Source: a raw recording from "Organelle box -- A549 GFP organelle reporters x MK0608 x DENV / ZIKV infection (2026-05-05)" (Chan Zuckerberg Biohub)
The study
Live A549 human lung adenocarcinoma cells, each well with one GFP organelle marker and one mCherry virus reporter, are filmed with or without dengue or Zika virus, and with MK-0608 (an inhibitor of viral genome replication) or its solvent DMSO.

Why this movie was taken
It is one field of well E3, uninfected and given 30 µM MK-0608, a drug-only condition to set beside uninfected DMSO (E2) and Zika with DMSO (E4). Top left: GFP-SEC61B, marking endoplasmic reticulum (maximum projection, which may not span the cells' whole depth). Top right: label-free phase, one plane. Bottom left: mCherry pAL17, a Zika translocation sensor; from general knowledge, not the record, such sensors are anchored in the endoplasmic reticulum and move into the nucleus once cut by the viral protease. Bottom right: merge, GFP green, mCherry magenta. Spinning-disk confocal, 0.353 µm per pixel, gamma 0.7; the brightest parts can saturate. Only 4 frames, at 0, 6, 12 and 18 h after the first, so cells can move, divide or detach unseen. Bleaching, drift and focus are uncorrected. Time of drug addition is not stated. Fields of one well may overlap and are not independent replicates.

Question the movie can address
How do cell number and shape, the endoplasmic reticulum marker and the sensor's distribution compare across 18 h in uninfected cells with the drug?

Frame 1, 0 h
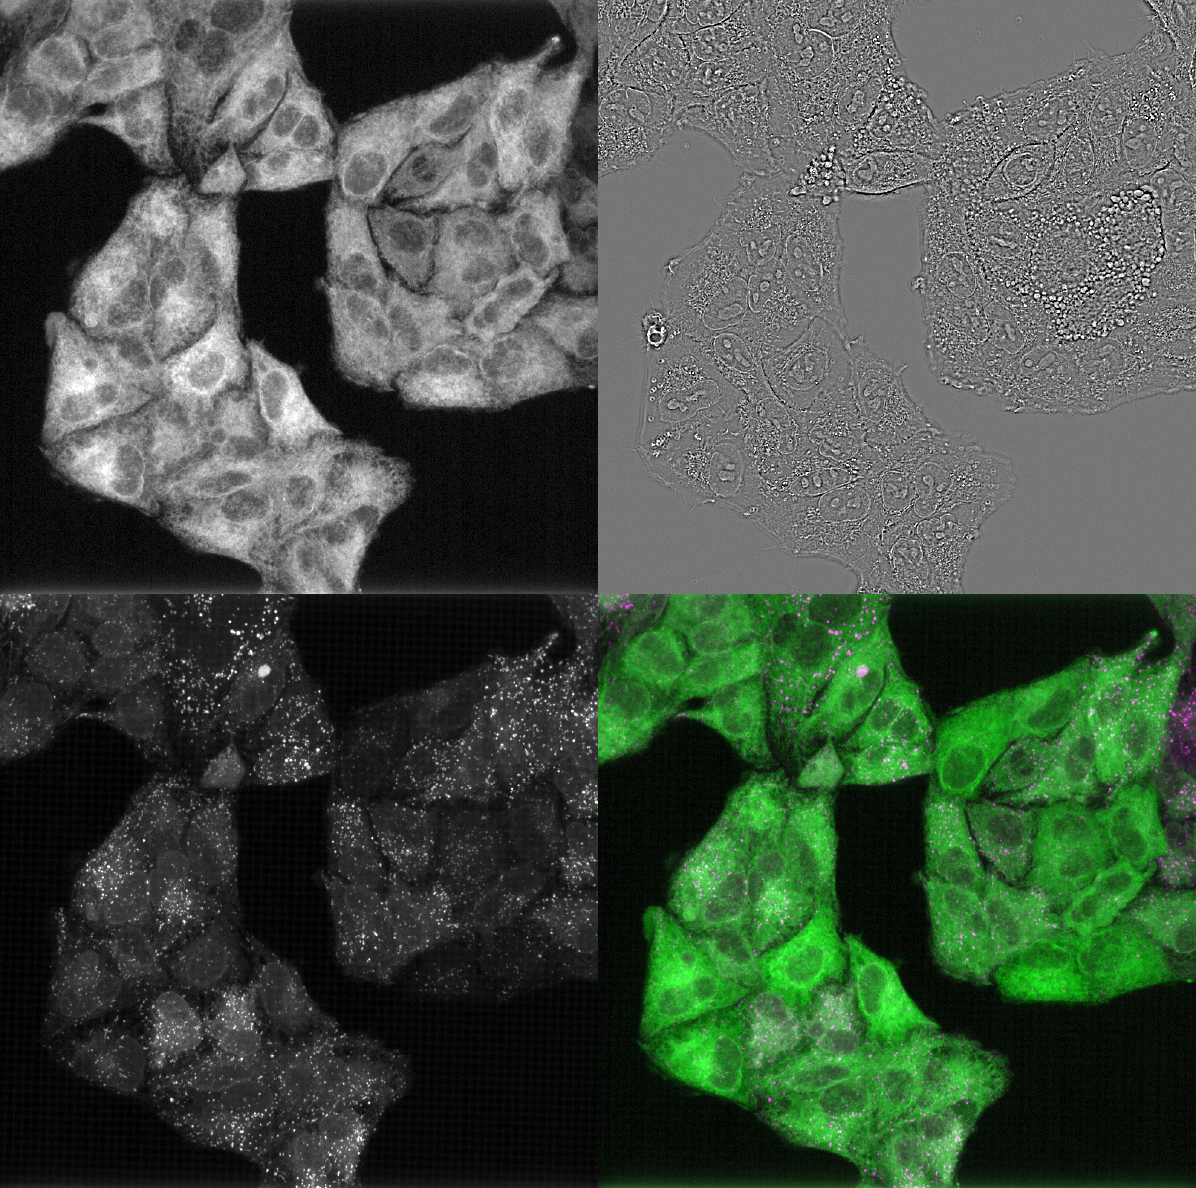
These A549 cells, an epithelial-like lung cancer line, are growing as cohesive islands of flattened cells with open substrate between them. SEC61B is part of the channel through which new proteins enter the endoplasmic reticulum, so its GFP fusion outlines that network: dense around nuclei, continuous with bright nuclear rims, thinner toward the island margins. Expression differs from cell to cell. Zika normally remodels this membrane to copy its RNA, and its protease would cut the sensor and release mCherry to nuclei. MK-0608, a nucleoside analogue, blocks viral RNA synthesis; with no virus here, the experiment asks whether the drug itself alters the cells or the sensor.

At this first time point most cells look spread and intact, with clear nuclei and nucleoli in phase. A few do not: a cluster of blebs sits where the islands meet, and one large area in the right-hand island is packed with refractile granules, perhaps vacuoles or lipid droplets. The sensor is mostly cytoplasmic puncta over a dim haze, not a clean reticulum; these are probably aggregates or lysosomes, where mCherry resists degradation. Several nuclei already carry faint mCherry, which without virus sets the background against which translocation must be judged. Prior drug exposure is unknown, so this is not necessarily an untreated baseline.

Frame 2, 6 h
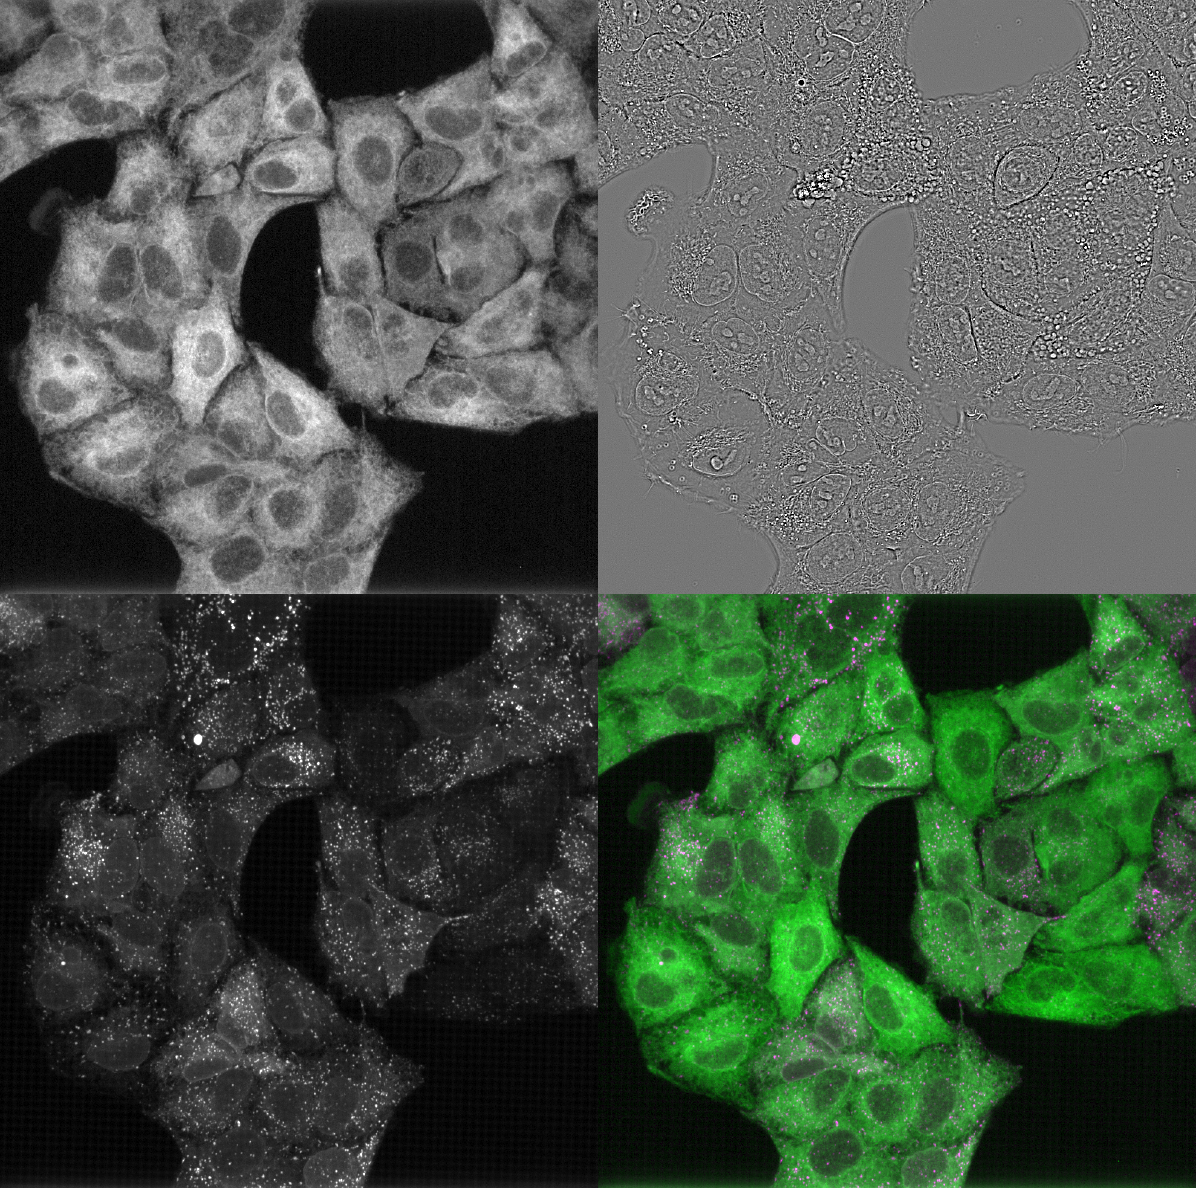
The uninfected cells keep moving and spreading under MK-0608, so the drug has not stopped cell migration. Cells cover about 80% of the field, up from about 71%. The left and upper islands, which touched only through a narrow contact beside the bleb cluster, now share a broad front of cells lining the central gap. At the gap's lower end the left and right islands have met through thin lamellae and a fine bridge, largely ahead of the endoplasmic reticulum, so phase shows the gap enclosed at roughly 800 µm². Protrusion into free space with contacts maintained is how epithelial-like cells close gaps. I see no rounded mitotic cell, but 6 h could hide a division.

SEC61B still forms a continuous network with rims around smooth nuclei, giving no sign of vesiculation or collapse. The granules in the right island are less concentrated, so their earlier packing was not a lasting state, whether they dispersed, were cleared or left the focal plane. A granular, rounded body with faint SEC61B now lies off the left margin, probably a dying cell or debris.

The sensor remains mostly punctate without general nuclear gain, as expected without viral protease; faint nuclear mCherry persists as background.

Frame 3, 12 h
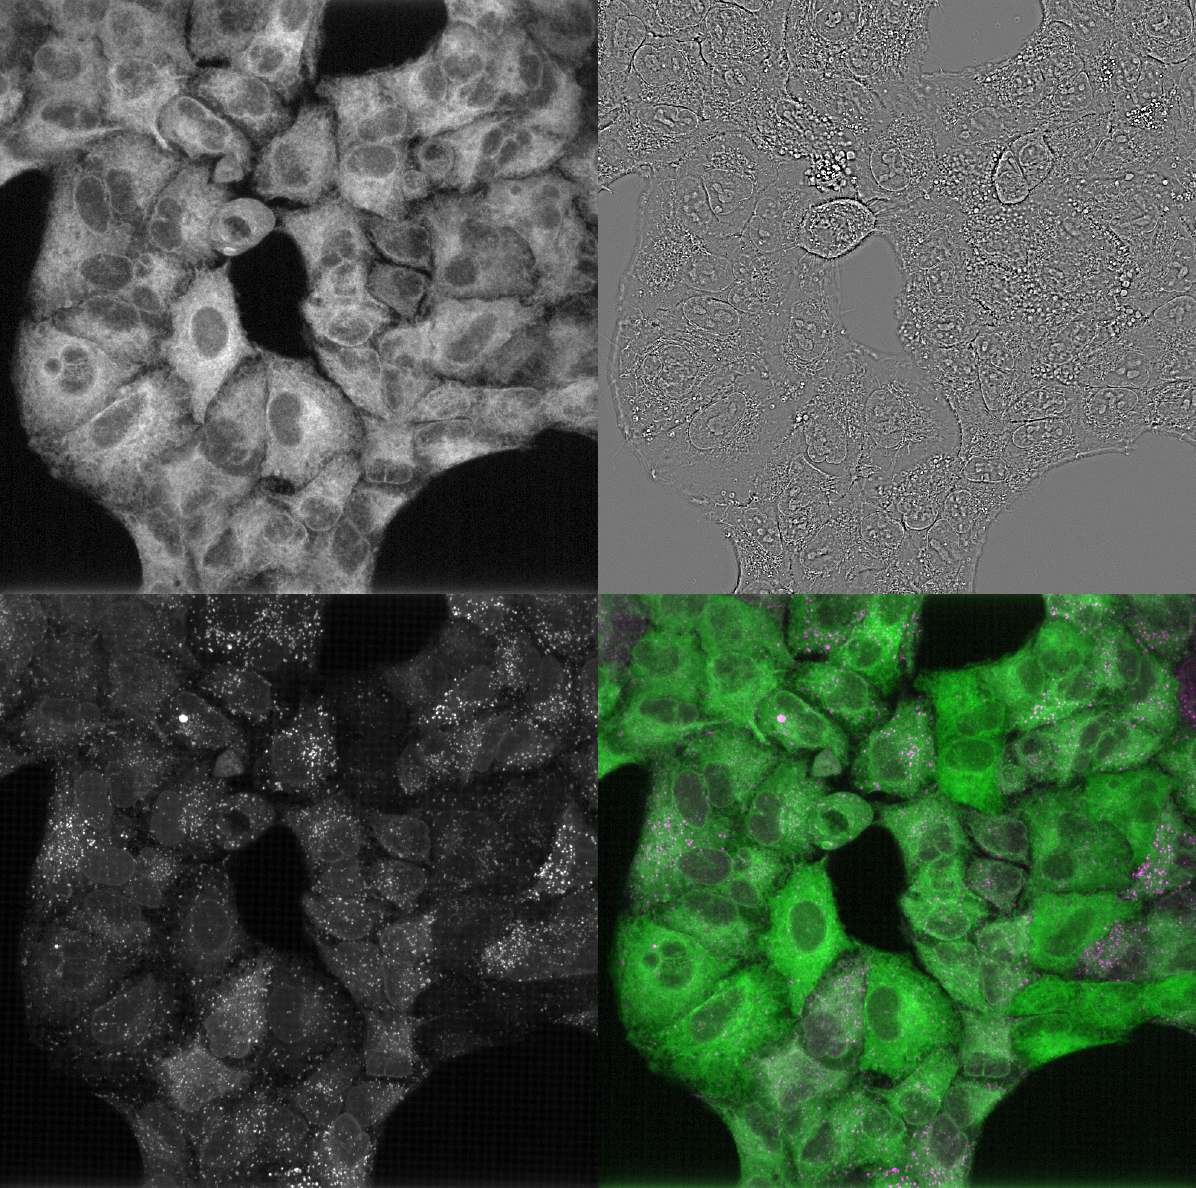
The cells have probably been dividing under MK-0608. On the right of the gap, a cell with weak SEC61B and a single nucleus has been replaced by two small neighbours with equally weak signal. Just above, a second weakly SEC61B-positive cell, compact and single at 6 h, has given way to two small cells pressed together behind a sharp common boundary, each with its own sensor puncta. A strongly SEC61B-positive, sensor-poor cell nearby now shows two nuclei. Daughters sharing their mother's expression level would explain all three, though the last could be binucleate. At the gap's upper end, a cell has rounded up around an irregular region that excludes both markers. Its smooth outline and radiating retraction fibres favour mitosis, with chromosomes displacing endoplasmic reticulum, but rounding before death is possible without a DNA label.

The islands have fused further: cells containing endoplasmic reticulum now occupy the gap's lower end, where mainly thin lamellae reached before, the gap has shrunk to about 460 µm², and the sheet's left edge has advanced. Proliferation and spreading probably both contribute.

Elsewhere, SEC61B keeps a continuous network and nuclear rims. The sensor remains punctate, with faint rims around some nuclei fitting a membrane-anchored fraction, and no general nuclear gain.

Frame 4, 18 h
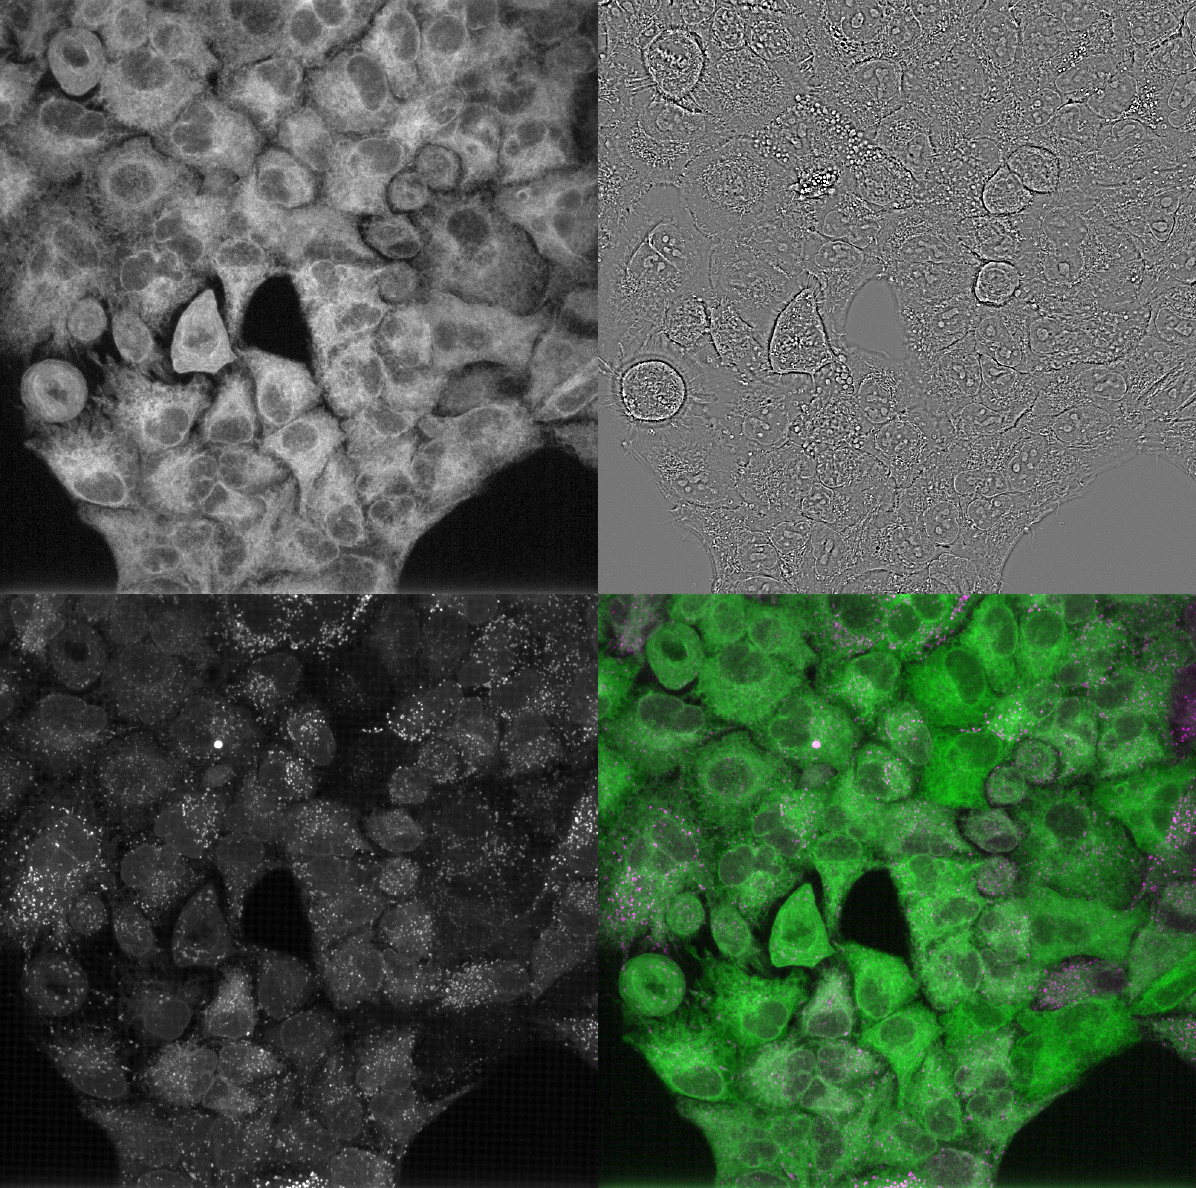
The cells keep proliferating and spreading late in the movie, so 30 µM MK-0608 has not visibly stopped either process. The free space at the top has filled, the central gap has shrunk to about 260 µm², and more small cells pack the sheet. Several cells are probably in mitosis at once. Near the upper-left corner, a rounded cell with retraction fibres holds a dense bar in phase beside a zone free of endoplasmic reticulum, probably a metaphase plate. A strongly SEC61B-positive cell near the gap has contracted into a wedge; short, condensed rods radiate where its nucleus was, the distinct nuclear rim is lost, and both markers are thinned there, as in prometaphase. At the left margin a cell has become a smooth sphere about 22 µm wide, with retraction fibres all round and SEC61B in concentric layers around a small marker-free centre. It is probably mitotic too, although without a DNA label loss of adhesion remains possible.

The rounded cell at the gap has given way to spread cells, which favours mitosis over death, though daughters cannot be traced. The strongly SEC61B-positive pair now looks like two separate cells, weakening the binucleate reading. The ragged dark clefts beside the rounded cells lack endoplasmic reticulum, but phase shows thin cytoplasm or retraction fibres across much of them, so they are mostly not bare substrate.

Most spread cells keep reticular SEC61B and nuclear rims, and the sensor stays punctate without general nuclear gain. Subtle drug effects cannot be judged from this well alone.

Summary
Uninfected A549 cells kept a connected endoplasmic reticulum while an epithelial-like culture filled in under MK-0608. At 0 h, flattened cells formed islands with SEC61B in dense perinuclear networks and nuclear rims. By 6 h, thin lamellae extending ahead of the endoplasmic reticulum had met and enclosed a central gap. By 12 h, two pairs of small neighbouring cells and a rounded cell suggested division. By 18 h, the upper space had filled and cells were crowded. One rounded cell held a probable metaphase plate, a contracted one showed condensed rods as in prometaphase, and a spherical one at the left was probably mitotic too. The clefts around them lacked endoplasmic reticulum but were mostly crossed by thin cytoplasm or retraction fibres.

The sensor stayed mainly in cytoplasmic puncta, probably aggregates or lysosomes, with faint nuclear rims and haze. It made no general move into nuclei, as expected without viral protease. Neither drug exposure time nor viral inhibition is tested here.

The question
This movie answers partly. A hand count gives roughly 50 nuclei at 0 h and nearly 80 at 18 h, without tracking; division probably contributes, but cells may also enter the field. Cell cover rises from about 71% to 92%. Most cells stay spread, and the most conspicuous rounding at 18 h is probably mitotic. SEC61B remains a network with nuclear rims in all four frames. The sensor remains punctate: sampled nuclei hold a steady 0.7 or so of the mCherry level around them, much as in two DMSO fields. In one Zika DMSO field, strongly nuclear mCherry and compact bright SEC61B masses appear from 6 h, so the same measure can detect translocation. Both DMSO fields also spread and fade slightly in SEC61B, and one contains metaphase-like and prometaphase-like cells at 18 h. Dividing forms and spreading are therefore not peculiar to the drug, but a few fields from single wells cannot exclude a modest effect on growth.

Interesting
1. One large mCherry body, about 3–4 µm across, appears beside nuclei near the upper gap in every frame, and no other body in the field matches it. If it is the same body, which is likely, a cell is retaining a stable aggregate or enlarged lysosome. LAMP1 and aggregate stains, with frequent imaging, would test this.

2. Several nuclei look lobed or clustered at 12 and 18 h, with SEC61B or sensor rims around the lobes. Paired nuclei within one cell outline are already present at 0 h, and DMSO cells show lobed nuclei too, so a drug cause is not needed. Failed cytokinesis or abnormal mitosis is possible, but overlapping cells and the known variability of cancer nuclei are alternatives. DNA and plasma-membrane labels, scored blind against DMSO, would separate these.

3. A blebbed cluster persists between the islands, at the same place as a small, angular body with SEC61B and diffuse mCherry, so the two are probably one object. The body shrinks from roughly 140 to 60 µm² by 12 h and is fainter by 18 h. It is probably a dying cell or fragment that neighbours clear slowly, with moderate confidence. Annexin V, caspase and phagosome markers would test death and engulfment.

